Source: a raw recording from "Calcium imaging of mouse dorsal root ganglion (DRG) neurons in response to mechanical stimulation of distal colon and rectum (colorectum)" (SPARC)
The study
The authors record from ganglia (T12 to S1) kept ex vivo with their nerves and the attached distal colon and rectum, and apply mechanical and chemical stimuli to the gut to find which DRG neurons respond and where they lie.

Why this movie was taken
It is one of many recordings in the collection, not chosen for what it shows, and may be uneventful. It shows an S1 ganglion of mouse 20200826 (zymosan group). VGLUT2 sensory neurons express the calcium sensor GCaMP6f (brighter when calcium rises); widefield. Only a small share of neurons serve the colon. The stimulus, read from the file name, is probably graded colorectal distension (steps from 15 to 60 mmHg); onset times are not recorded. Left: fluorescence as deposited, reduced in size. Right: same field, aligned, showing each spot's rise over baseline relative to its surroundings (black none, white 8%), lightly smoothed; it hides field-wide changes, and focus shifts, movement or debris can light it up. Rings or crescents there when tissue shifts are probably dust. 175 frames, one kept in 7 of 1225, so brief events can be missed. No time stamps; complete recordings in this series last about 30 to 35 s. Scale unknown.

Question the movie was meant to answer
Do any neurons in this ganglion change their calcium signal during the recording, and if so which, when and for how long?

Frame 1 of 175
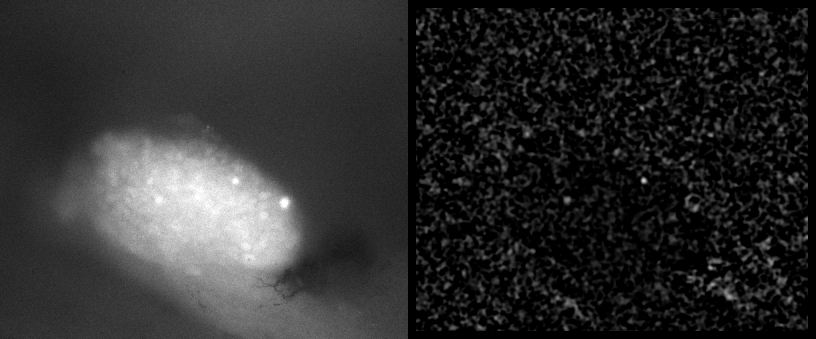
This is an S1 dorsal root ganglion, a packed oval of sensory cell bodies still wired to the distal colon and rectum. Each neuron sends one branch to its target tissue and another toward the spinal cord. When the gut wall stretches, mechanosensitive endings of colonic afferents fire. Spikes that invade the soma open voltage-gated calcium channels, and GCaMP6f brightens, typically fading over about a second or more once firing stops. Distension would therefore be expected to light up a few scattered somata, since most S1 neurons serve other tissues. In other work, intracolonic zymosan sensitises such afferents, but one recording cannot test that.

At the start the ganglion is mostly quiet. Its diffuse glow is resting GCaMP6f from many overlapping, out-of-focus cells, and a paler nerve or root runs beneath it. The dark branched cells on that tissue are probably melanocytes. A few somata stand out, which may reflect high sensor expression or high resting calcium. Two of them, a bright one in the upper half toward the brighter end and a fainter one nearer the centre, already sit slightly above baseline, so they may be active or just settling. The brightest body, at the ganglion's edge, shows only a rim in the change map, which fits a small tissue shift better than calcium entry.

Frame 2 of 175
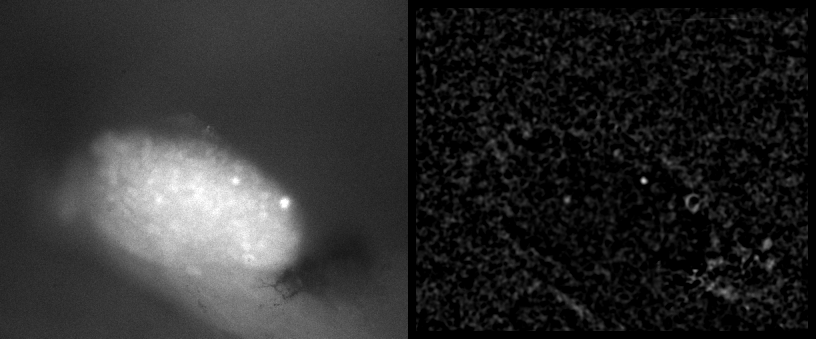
No neuron begins a new calcium response over this interval, which is probably about 0.2 s if the recording has the usual length for the series. The small soma in the upper half stays above baseline at about the same level, and the fainter one nearer the centre persists weakly. Their persistence makes random camera noise an unlikely cause. GCaMP6f decays slowly in a cell body, so the signal could be the tail of firing from before the recording, or continuing low-rate spiking. A settling baseline is still possible, and nothing yet ties either cell to the colon.

The tissue itself does not visibly move or lose focus: the pigmented branches stay equally sharp. The faint signal around them and along the nerve's edge was already there in the first frame and is simply easier to see as the grain falls. There are no neuronal somata there to respond, so the ganglion probably sits slightly differently now than during the period taken as baseline, and part of the signal in the two somata could have the same origin. The rim around the brightest body also persists without its centre filling in, which still argues against calcium entry there.

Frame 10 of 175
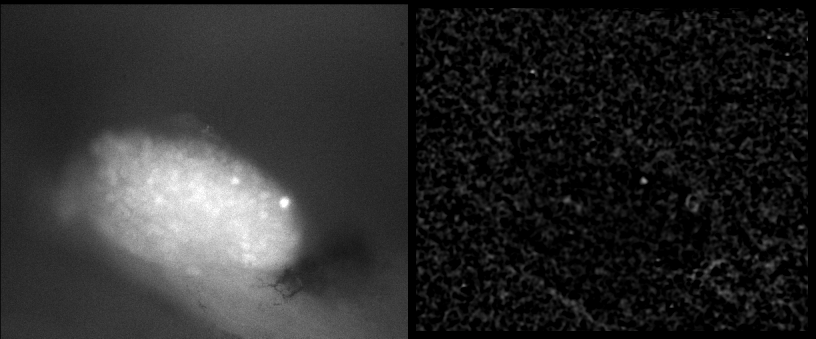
The ganglion begins to be displaced at about frame 7, and no neuron starts a new calcium response over these eight frames, probably about 1.5 s. A blank strip opens along the frame's edge as realignment follows the tissue, reaching about 2% of the ganglion's length by the end. Another distension recording of this ganglion, and one from a different mouse, shift within a frame of the same point. The first step of a timed distension tugging on the attached nerve is therefore a likely cause, although pressure is not recorded here.

The two somata that began above baseline drift down, mostly once the displacement starts. The small one in the upper half stays distinct but ends dimmer, and the fainter one near the centre weakens. A slow fall like this could be GCaMP6f releasing calcium as a soma clears what entered during firing before the recording began. However, the signal around the pigmented cells and beside the nerve, which cannot come from neuronal somata, fades over the same interval, and the rim around the brightest body changes shape. Movement could therefore explain much of the decline in both cells. Nothing yet looks like recruitment by gut distension, which should bring somata up from baseline.

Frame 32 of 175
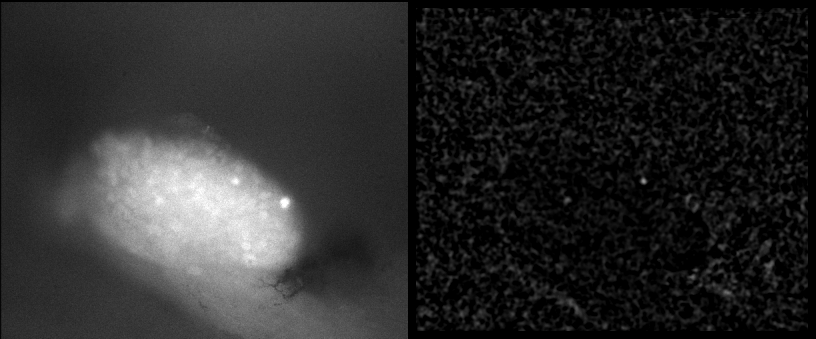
The ganglion is held in a small displacement and then released, and no neuron is clearly recruited over these 22 frames, probably about 4 s. The displacement creeps up to just under 3% of the ganglion's length and largely collapses between the last two frames, about 25 frames (probably 4.5 to 5 s) after it began. Related work with this preparation applies distension in 5 s steps (PMC6513768), so a distended colon pulling on the nerve is the likely cause.

The small soma in the upper half stays slightly above baseline throughout, dimming a little and then beginning to recover. The fainter one near the centre sinks toward the background, then returns weakly at the end. Renewed firing could do this, but the signal beside the nerve and around the pigmented cells also fades through the middle of the interval and starts to come back with these somata. That tissue contains no neuronal somata, so a shared shift in position or focus explains the pattern more simply.

My earlier suggestion that both cells were clearing calcium from firing before the recording now looks weaker, because a decay tail should not rebound without new calcium entry. The upper soma's persistence still allows steady low-rate spiking, but a bright cell shifting slightly in focus could look the same.

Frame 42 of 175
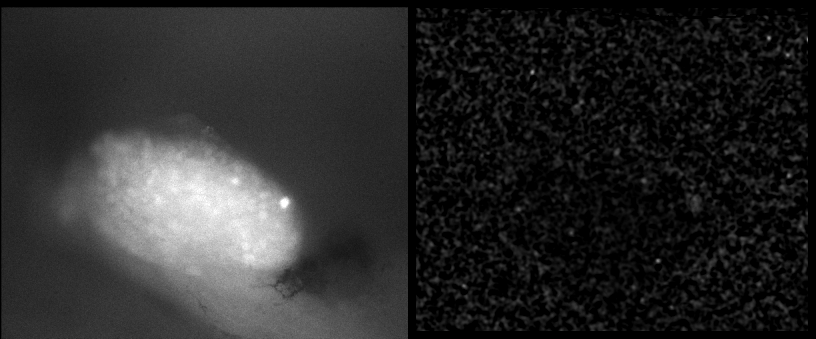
The ganglion is displaced a second time at the end of this interval, and no neuron shows a convincing calcium response. For most of these ten frames, probably just under 2 s, the upper and central somata both stay slightly above baseline, having come back with the release. Then, at about frames 40 to 41, the tissue shifts by about 3.5% of the ganglion's length, more than the first time. The upper soma and the signal beside the nerve and around the pigmented cells fall together, and the central soma weakens with them. A shift in position and focus explains this shared drop better than an end to firing.

The rim around the brightest body becomes a faint, diffuse patch at the same moment, more likely from refocusing than calcium entry. Specks outside the ganglion return too; they travel with the camera frame rather than the tissue, so they are dust on the optics. This displacement starts about 33 frames after the first, and the other distension recordings I compared shift at the same point. A second, higher distension step is therefore the likely cause, although pressure is not recorded. Steady spiking in the upper soma now looks less likely.

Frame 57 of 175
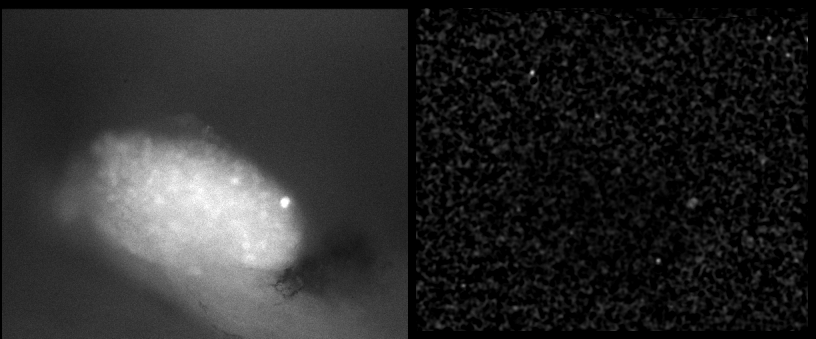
No neuron shows a clear calcium response over these 15 frames, probably just under 3 s, but the brightest body at the ganglion's edge now needs closer watching. Its faint, diffuse patch becomes more compact and, by the end, covers much of the cell body instead of outlining it. A small calcium rise in that soma could look like this. However, the change is only slight and wavers in shape and position, while the body looks rounder and the pigmented branches crisper, so refocusing after the displacement remains the simpler explanation.

The small upper soma sinks into the background and does not recover, and the central one stays lost too, which fits a lasting change in tissue position and further weakens the case for ongoing spiking in either. A tiny spot near the ganglion's lower edge persists, but it is smaller than a soma and resembles the specks outside the ganglion, so it is probably dust.

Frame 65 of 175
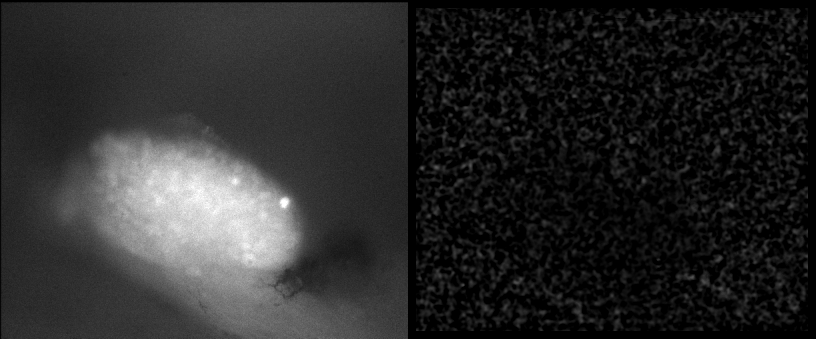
No neuron shows a calcium response over these eight frames, probably about 1.5 s; instead, the ganglion is released again and moves most of the way back toward its earlier position. The brightest body at the ganglion's edge holds its slight elevation almost to the end, then loses most of it between the last two frames, probably within about 0.2 s. A soma clearing calcium would usually leave a slower GCaMP6f decay. The specks outside the ganglion, which cannot be neurons, fade and disappear at nearly the same moment, as the blank strip at the frame's edge narrows and the body's outline becomes less round. The possible small calcium rise I flagged in that body is therefore better explained by position and focus.

The small spot near the ganglion's lower edge goes with the specks, confirming it as dust. The upper soma starts to reappear in the last frame or two, exactly as the tissue returns, so this is no sign of renewed firing. The hold again lasted about 25 frames, as the first did, which fits timed distension steps pulling on the nerve better than handling or fluid flow.

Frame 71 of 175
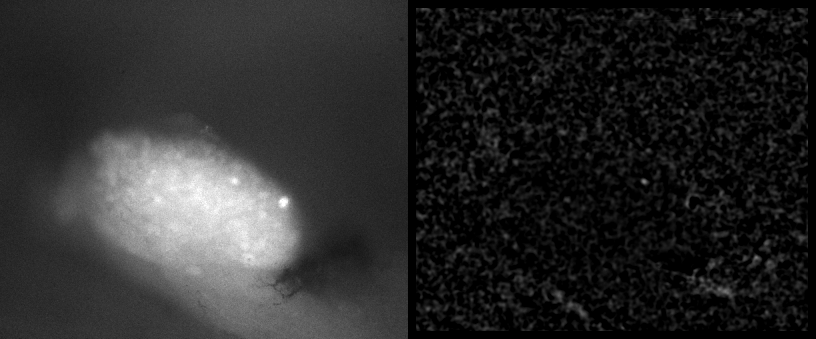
The ganglion appears to be settling back toward its starting position, and no neuron shows a convincing new calcium response. The small upper soma does climb above baseline again, rising over six frames, probably about 1 s. On its own, this could pass for GCaMP6f reporting a short run of spikes. However, the signal along the nerve and around the pigmented cells returns over the same frames, and a one-sided rim reappears at the brightest body while its centre stays dark. All of these were present at the start and vanished with the displacement, so the soma probably brightens because it returns to its earlier position and focus.

This corrects my earlier reading that the displacement was lasting: it was largely reversible. A slow relaxation of pull from the attached gut or nerve could produce such a return, but that is a guess. Modest firing in the upper soma cannot be excluded, though its link to tissue position now looks stronger.

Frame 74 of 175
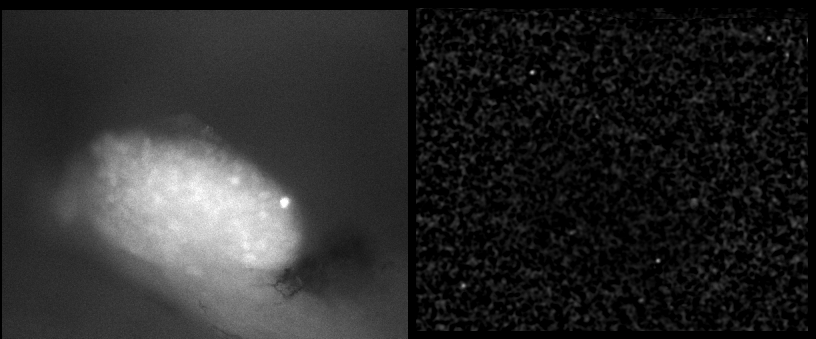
The ganglion is displaced a third time, and no neuron shows a convincing calcium response. Within two frames, probably under half a second, the small upper soma loses most of its elevation, the signal along the nerve and around the pigmented cells fades, and the rim at the brightest body gives way to a faint, diffuse patch. The specks outside the ganglion and the tiny spot near its lower edge return together, as the blank strip at the frame's edge widens.

The pattern repeats the previous displacement but is slightly larger, about 4.5% of the ganglion's length against 3.5%, so the upper soma's signal appears to follow tissue position rather than spiking; GCaMP6f in a soma would rarely clear this fast. My last note's idea that the ganglion was settling back was premature, since the return was only brief. All three displacements began about 33 frames apart, and each is larger than the one before. That is what a stepwise-filled colon pulling on the attached nerve would produce; spontaneous contractions or handling would be unlikely to be so regular.

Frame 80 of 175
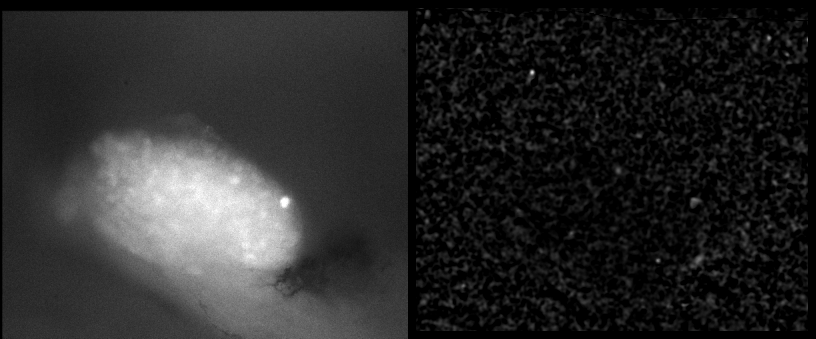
The ganglion keeps drifting in its displaced state, and no neuron shows a convincing calcium response over these six frames, probably about 1 s. The brightest body at the edge comes closest: its faint patch becomes more compact and slightly stronger by mid-interval, then levels off. Calcium entering a soma during modest firing could rise like this. However, the same patch developed after the previous displacement and vanished when the tissue moved back.

Other structures change alongside it. One speck outside the ganglion stretches into a short streak, another fades with the spot near the lower edge, and a faint patch appears where the ganglion's tip meets the pigmented cells. Continued movement or refocusing explains these together better than firing.

A very faint spot in the ganglion's upper half stands out only in the last frame, too briefly to call a response. The upper soma shows no clear recovery, so renewed spiking there remains unsupported.

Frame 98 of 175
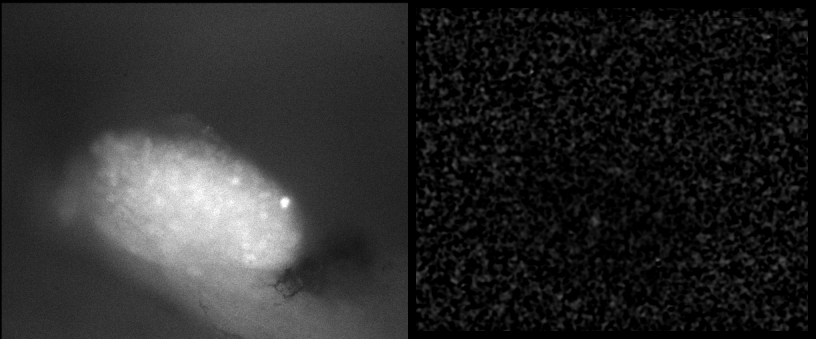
One soma in the middle of the ganglion probably begins a small calcium rise late in this interval of 18 frames, about 3.5 s. It is a different cell from the faint central soma. It starts to brighten at about frame 90, while the ganglion is still held displaced, and stands about 2% above its surroundings at the end. The tissue immediately around it stays level, and the rise runs on through the release, so movement does not readily explain it. The signal is close to the noise, its onset matches no displacement step, and nothing yet ties the cell to the colon.

The rest of the ganglion follows tissue position. It stays displaced until about frame 96, then shifts back. The brightest body keeps its small elevation roughly steady, then loses most of it within about three frames, together with the specks outside the ganglion, the spot near its lower edge, the diffuse signal around the pigmented cells and a few faint spots that had appeared along the far margin. Position explains that plateau better than calcium entry.

The faint upper-half spot from my last note soon disappears and does not return, so it was probably noise. The upper soma has not risen again.

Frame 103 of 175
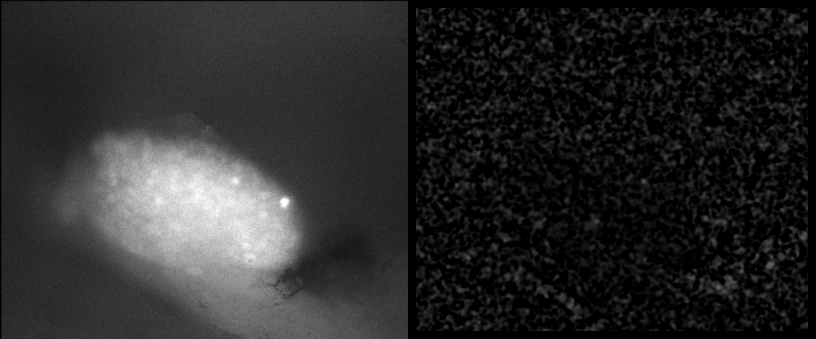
The mid-ganglion soma stays faintly elevated over these five frames, probably about 1 s, dipping at about frame 101 and brightening again by the end. Two small humps like this could be GCaMP6f reporting two short runs of spikes, although the signal remains close to the noise. In another recording of this ganglion, the soma at the same place is clearly brighter in the first few frames, by about 3%, and fades over roughly 1 s before any displacement is complete, so this cell can be active. A real but weak calcium rise here is therefore more likely than noise. It occurs after the release, so it is not a plain response to held stretch.

The ganglion continues back toward its starting position and focus. The small upper soma reappears faintly about one frame in and stays weakly visible, while the diffuse signal around the pigmented cells and along the nerve, where there are no neuronal somata, builds over the same frames. That again points to position rather than firing in the upper soma. The brightest body shows no filled-in rise.

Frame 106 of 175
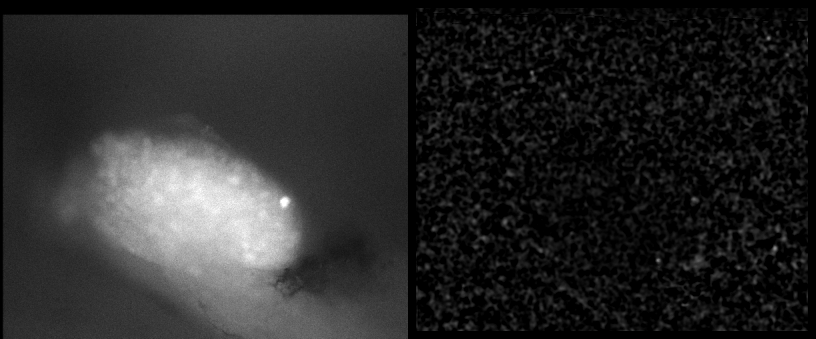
The ganglion is displaced a fourth time, and the mid-ganglion soma's weak calcium signal fades over these three frames, probably about 0.6 s. That soma is still elevated one frame in and is mostly gone by the last. Clearing of calcium would look like this, although the displacement arrives at the same time and may hasten the loss.

The small upper soma is still faintly above baseline one frame in, then sinks into the background with the band along the nerve. In the last frame the blank strip widens abruptly to about 6.5% of the ganglion's length, already more than in any earlier hold. The specks outside the ganglion and the spot near its lower edge reappear, and a faint patch forms at the brightest body. That patch could be mistaken for the start of a calcium rise, but it has appeared with each of the larger displacements, so position and focus explain it better.

The return I described in my last note was therefore cut short. The onset again comes about 33 frames after the previous one and the shift is larger again, as expected if the colon is filled in timed, rising steps. Such movement could also hide a small, genuine response in any soma.

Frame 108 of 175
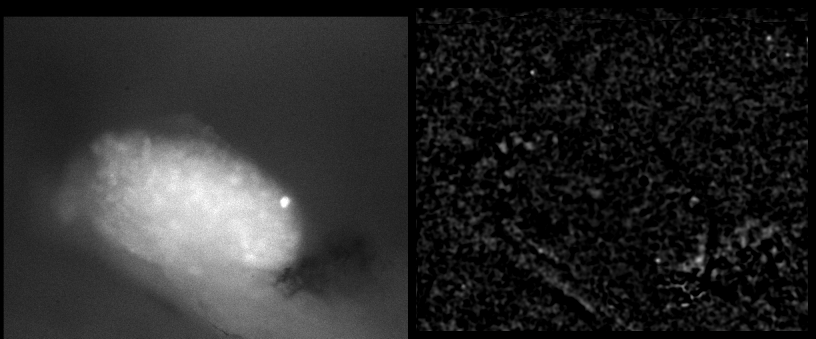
The ganglion is pushed further out of place, to about 8% of its length, and no neuron shows a new convincing calcium response. Within one frame, probably about 0.2 s, signal along the nerve's edge, the ganglion's tip and the pigmented branches strengthens sharply, then largely holds. The branches light up as fine lines because they lose sharpness and look less dark; they are not neuronal somata, so this marks defocus and displacement.

A cluster of small patches also appears along the ganglion's opposite end. Several somata recruited together by strong distension could look like this. However, the fluorescence of these cells does not rise: the tissue between and around them darkens, so they only stand out more. They also come up with the nerve and pigment changes, so movement and refocusing are more likely. The brightest body's patch strengthens slightly with them, and the upper soma does not return.

Unlike the earlier displacements, nerve and pigment signal now appears alongside the specks instead of vanishing. The simplest reading is that the pull has carried the tissue past its earlier positions and tilted it through focus. A higher distension step would do this, but pressure is not recorded.

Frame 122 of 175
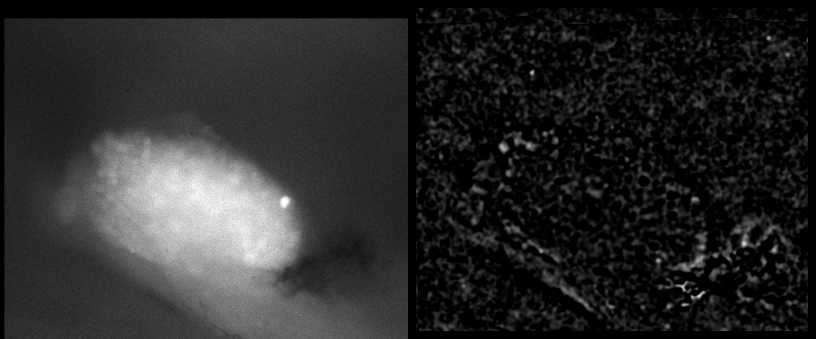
The ganglion is held in its larger displacement and creeps slightly further, and no neuron shows a convincing calcium response over these 14 frames, probably about 2.5 s. The cluster at the end away from the pigmented cells deserves the closest look: its small patches persist, strengthen a little and spread into an arc. Several somata firing throughout a held distension could give such a plateau. However, the fluorescence of these cells stays level or slightly below what it was before the displacement, while the tissue around them is dimmer. The far end also looks crisper than before, as the middle of the ganglion and the pigmented branches blur. A ganglion tilted through focus therefore explains the arc better than calcium entry, although it could hide a small response within the cluster.

The brightest body's elevation stays capped on one side and does not grow or fill in evenly, so it gives no support for calcium entry. The upper soma is at its most blurred: its centre has dimmed while a faint halo around it has gained, as a defocused cell would look. Sustained tension from a filled colon probably holds the tissue here, but pressure is not recorded.

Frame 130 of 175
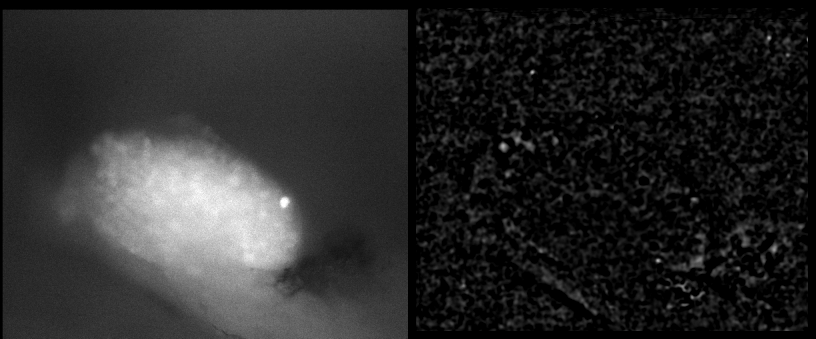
The ganglion stays in its larger displacement for most of these eight frames, probably about 1.5 s, then starts to return, and no neuron shows a convincing calcium response. Between the last two frames, probably within about 0.2 s, signal along the nerve, at the ganglion's tip and around the pigmented branches drops together as the blank strip narrows to about half its width. The hold has lasted about 24 frames, like the earlier ones, so release of tension from a timed distension step is the likely cause.

The cluster at the opposite end is worth following. Its arc breaks up into a few compact spots during the hold, and these dim only modestly when the nerve signal falls. Somata still clearing calcium could outlast the movement in this way. However, these cells never gained fluorescence of their own during the hold, and the return is incomplete, with the specks outside the ganglion and the cap on the brightest body also persisting. Residual displacement and focus therefore remain the better explanation. The upper soma does not yet stand above baseline, though its blurred centre begins to sharpen in the last frame.

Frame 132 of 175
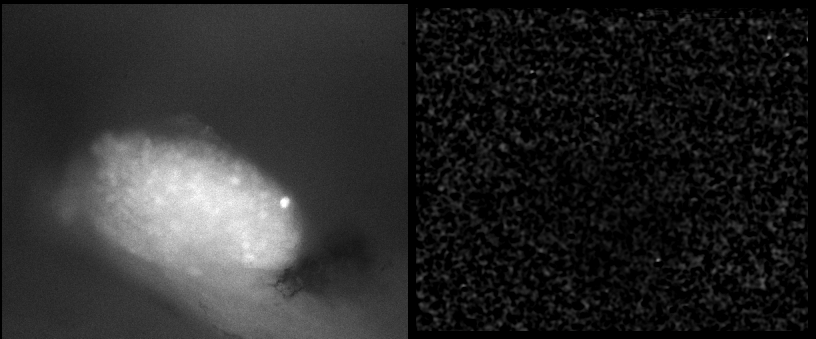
The ganglion makes most of its recoil from the larger displacement within two frames, probably about 0.4 s, and no neuron shows a convincing calcium response. The pigmented branches sharpen while the signal they gave, together with that along the nerve's edge and at the ganglion's tip, sinks toward the background.

The compact spots at the opposite end lose their contrast as well. One still stands out after the first frame, but by the second the whole cluster is nearly lost, as is the cap on the brightest body. A DRG soma clearing calcium after a held response would probably fade more slowly, and these spots rose and fell with tissue that contains no neuronal somata. The small upper soma does the opposite: it is still below its baseline but regains much of its lost brightness over the same two frames, as a cell coming back into focus would.

The specks outside the ganglion and the spot near its lower edge remain, dimmer, so the tissue is not fully back at its starting position. Tension easing as the colon empties probably produces this recoil, but pressure is not recorded.

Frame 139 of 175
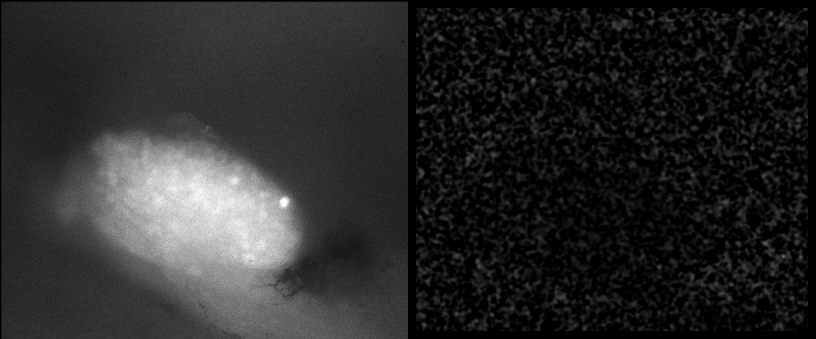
No neuron shows a calcium response over these seven frames, probably just over 1 s; the ganglion creeps the last part of the way back and then lies nearly still. The tiny spot near its lower edge and the specks outside it fade over much of the interval, which suggests slow relaxation after the fast recoil.

This quiet period is a useful test of the held displacement. Somata that had fired strongly would probably still carry some GCaMP6f signal, yet neither the cluster at the far end nor the brightest body ends clearly above the noise. That further favours movement for both, although weak or brief firing could already have cleared.

Faint diffuse signal begins to gather around the pigmented cells, as in earlier returns, and the small upper soma regains brightness with it, reaching only a trace above baseline in the change map. That keeps its signal tied to tissue position. Viscoelastic relaxation of the nerve and gut could produce this slow settling, but that is a guess.

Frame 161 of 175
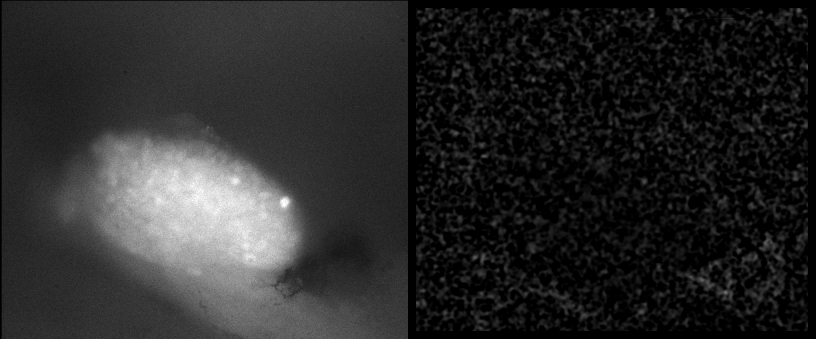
No neuron shows a convincing calcium response over these 22 frames, probably about 4 s, and the ganglion stays nearly still. This is the longest undisturbed stretch so far, so a strong, sustained GCaMP6f rise in an in-focus soma should have been easier to see here than during the displacements. The brightest body, the far-end cluster and the soma that rose faintly after the third hold all stay near the noise. One other interior spot brightens by about 1% at about frames 142 to 149, too little to separate safely from noise. There is therefore no sign of delayed or continuing strong firing after the held displacement, although weak, brief or out-of-focus activity could still be missed.

The changes that do build are gradual. A faint, diffuse signal wavers but grows around the pigmented cells and, by the end, along the adjoining nerve, where there are no neuronal somata. The small upper soma slowly strengthens with it and is a weak but visible spot in the second half of the interval. This repeats the earlier returns, so slow settling or refocusing explains both better than renewed spiking, and the positional explanation for that cell holds.

